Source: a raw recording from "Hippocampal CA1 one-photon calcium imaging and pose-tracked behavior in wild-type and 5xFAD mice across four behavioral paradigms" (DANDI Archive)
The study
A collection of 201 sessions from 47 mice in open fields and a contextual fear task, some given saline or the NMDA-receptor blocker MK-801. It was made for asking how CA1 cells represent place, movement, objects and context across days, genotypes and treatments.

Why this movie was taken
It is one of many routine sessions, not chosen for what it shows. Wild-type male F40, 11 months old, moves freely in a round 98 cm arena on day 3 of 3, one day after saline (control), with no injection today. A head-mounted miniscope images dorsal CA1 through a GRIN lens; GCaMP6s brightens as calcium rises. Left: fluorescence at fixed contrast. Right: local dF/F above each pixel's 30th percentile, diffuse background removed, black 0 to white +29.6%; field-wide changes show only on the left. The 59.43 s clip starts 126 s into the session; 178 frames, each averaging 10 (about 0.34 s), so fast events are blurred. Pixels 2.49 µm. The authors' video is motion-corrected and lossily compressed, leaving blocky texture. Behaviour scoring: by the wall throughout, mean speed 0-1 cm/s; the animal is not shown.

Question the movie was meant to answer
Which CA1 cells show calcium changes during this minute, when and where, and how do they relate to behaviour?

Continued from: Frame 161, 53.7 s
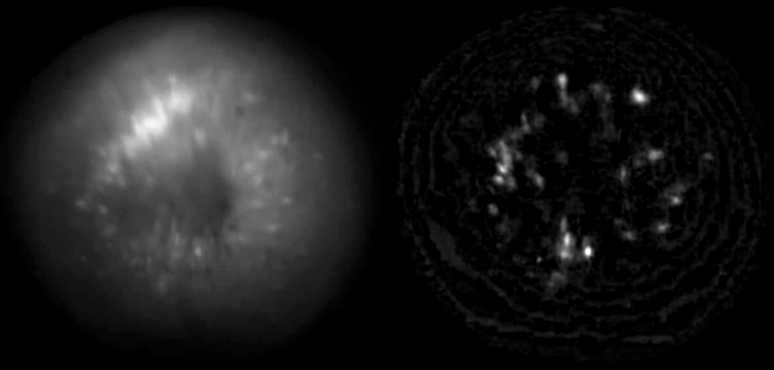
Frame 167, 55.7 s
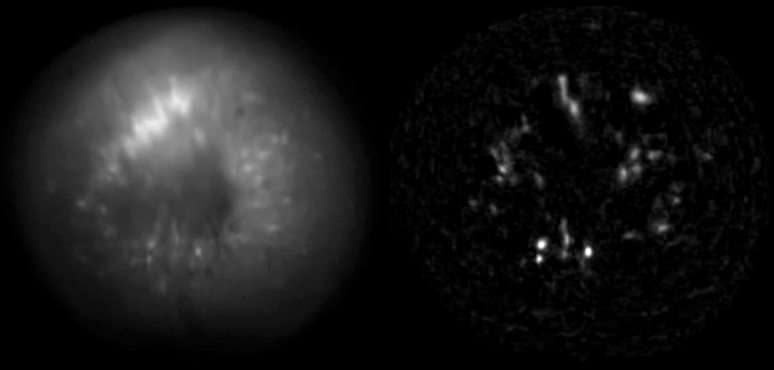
CA1 extends the local recruitment at the edge of the dim centre to two adjacent cells, across the elongated source from the compact burster. These are the touching row pair that fired at 33-39 s, so known partners are recruited again. One jumps at 54.4 s and the other follows at 54.7 s, when both are near their peaks and sharp in raw fluorescence. They probably fired bursts within a few hundred milliseconds of each other, consistent with shared input. The elongated source weakens slowly. The compact cell still looks bright, but its raw signal has declined steadily since 54.1 s, as after a single burst.

At the bright patch's outer-edge cell, the tail becomes a continuous streak by 54.7 s. Its centreward spot then brightens while the outer end barely changes, favouring an overlapping neighbour over spikes invading one dendrite, though local dendritic calcium entry remains possible.

On the flank, two sources bordering the dim centre strengthen at 55.4 s and another joins by 55.7 s, so recruitment again spreads in steps. The haze below the elongated source disappears with the edge rings, supporting earlier doubt about faint rises; the compact bursts outlast them.

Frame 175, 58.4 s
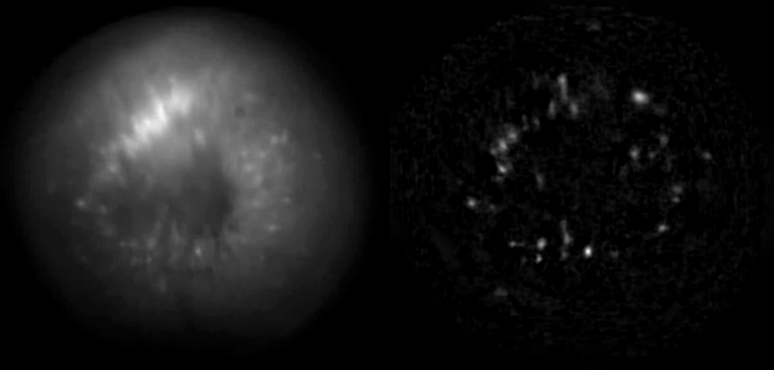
CA1 lets the recent bursts decay while new, modest recruitment moves along cells beside the bright patch. The row pair fades steadily as spiking wanes. The compact burster outlasts it, but along one smooth decay, so it probably clears calcium more slowly and need not still be firing. The flank sources bordering the dim centre peak around 56.1 s, then fade.

Beside the patch, the mottled cluster resolves into one compact source by 56.7 s, a second by 57.1 s and a third closer to the patch by 58.1 s. A slight focus change could contribute to the first steps, which coincide with edge rings, but the third follows after the rings fade, so staggered firing is likely. An outer cell between that cluster and the row brightens over 56.1-56.7 s and also stands out in raw fluorescence, and two small row sources light again at 57.1 s.

The patch's outer-edge streak loses its centreward spot faster than its outer end, and a new spot appears alongside at 57.1 s, strengthening the case for overlapping cells over one dendrite. Turnover thus continues in a nearly still mouse, although its cause remains untested.

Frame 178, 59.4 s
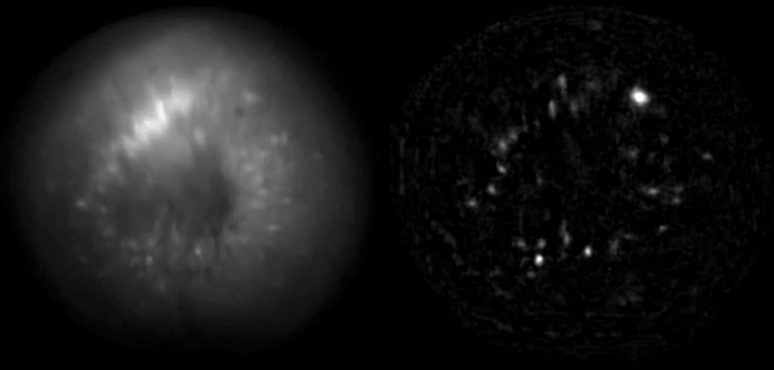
CA1 ends the minute still turning over, with two separate cells firing most strongly on different time courses. An isolated cell between the bright patch and the flank, the one that fired at 43.6 and 51.0 s and moderately active at 58.4 s, climbs over about a second to the display ceiling and brightens in raw fluorescence, as repeated spikes or slow indicator rise would produce. Its third rise in sixteen seconds shows a cell returning to activity with no evident change of place or speed. In the row, the cell that has burst repeatedly since 21.5 s stays weak until 59.1 s, then doubles its raw signal by 59.4 s while its touching neighbour keeps fading. They probably shared drive at 54.4-54.7 s but can fire independently.

Beside the patch, a new source appears at 59.1 s at the end of the chain away from the patch, while the mottled cluster fades. This weakens my suggestion that recruitment moved toward the patch. A flank source emerges only at 59.4 s, with edge rings, so it is less secure.

With behaviour nearly constant, this minute cannot link these cells to movement or place; internally generated activity, including ripples, remains plausible but untested.

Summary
Dorsal CA1 worked by sparse, shifting recruitment: most cells stayed near baseline while small sets fired. Each burst admitted calcium, which GCaMP6s reported as a rise over a second or so and a smooth decay, with time constants of about 3 to 11 s in the cells measured. The minute opened with decay from unseen earlier activity, while one cell fired to a peak at 2.4 s and then faded for the next half minute. Scattered cells rose together near 8.7 s. After a quieter stretch, a row cell burst at 21.5 s, and recruitment rolled through many sites from 22 to 30 s. Several separated cells started together at 30.6 s, the row and flank near 33 s, and separated cells again around 37-39 s and 43.6 s. Individual cells dominated until a group near the row fired at 53.4-54.7 s. At 59.4 s an isolated cell near the bright patch was strongest. Only the starts near 8.7 and 30.6 s were more concentrated in one frame than randomly shifted cells usually gave, and only slightly; over about a second no wave exceeded chance. Ripples or changing internal input are possible, but no electrical recording tests this.

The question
The movie answers this partly. It shows when and where sources were active: mostly compact cells ringing the dim centre, in the bright patch, flanks and row. Examples are the strongest cell at 2.4 s, the row cell from 21.5 s, the patch's outer-edge cell at 23.5, 30.9 and 44.6 s, and the isolated cell at 43.6, 52 and 59.4 s. Exact cell counts and onset order remain uncertain because sources overlap, sampling is slow and edge rings accompany some faint rises. Long spells at the display ceiling do not show continued firing, since raw fluorescence was often already falling. The relation to behaviour is not answered: the mouse stayed nearly still by the wall and is not shown. Activity clearly changed without much movement, but place, immobility and ripple coding cannot be separated.

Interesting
1. One row cell burst about nine times from 21.5 s on, a few seconds apart (21.5, 24.5, 26.9, 30.9, 38.9, 43.0, 47.0, 54.7 and 59.4 s), sometimes with its touching neighbour and sometimes alone. It could be an excitable cell or one coding the current location; firing in ripples can be place-selective in resting mice [PMC11309959]. Recurrence is sure, its meaning is not. Extract cells from full-rate data and compare other wall positions and days.

2. Several bursts follow weak activity (21.5, 26.2, 33.2, 50.4 s), although others, such as 37.6 s, rose abruptly. Building drive or facilitation could explain this, as could slow indicator summation. Confidence is moderate. Voltage imaging would separate these and test whether joint starts are ripples, because CA1 ensembles can also synchronise during immobility outside contralateral ripples, locked to theta [PMC12517686].

3. Streaks tend to point toward the dim centre, and sites along them fire at different times (12.4, 19.5, 38.6, 48-50 s). A similar dim centre and ring of elongated sources appear in another session of this mouse. Overlapping cells stretched by off-axis GRIN aberration now fit better than single dendrites, though dendrites are not excluded. Test with two-photon imaging of sparsely labelled cells and measured lens point-spread functions.

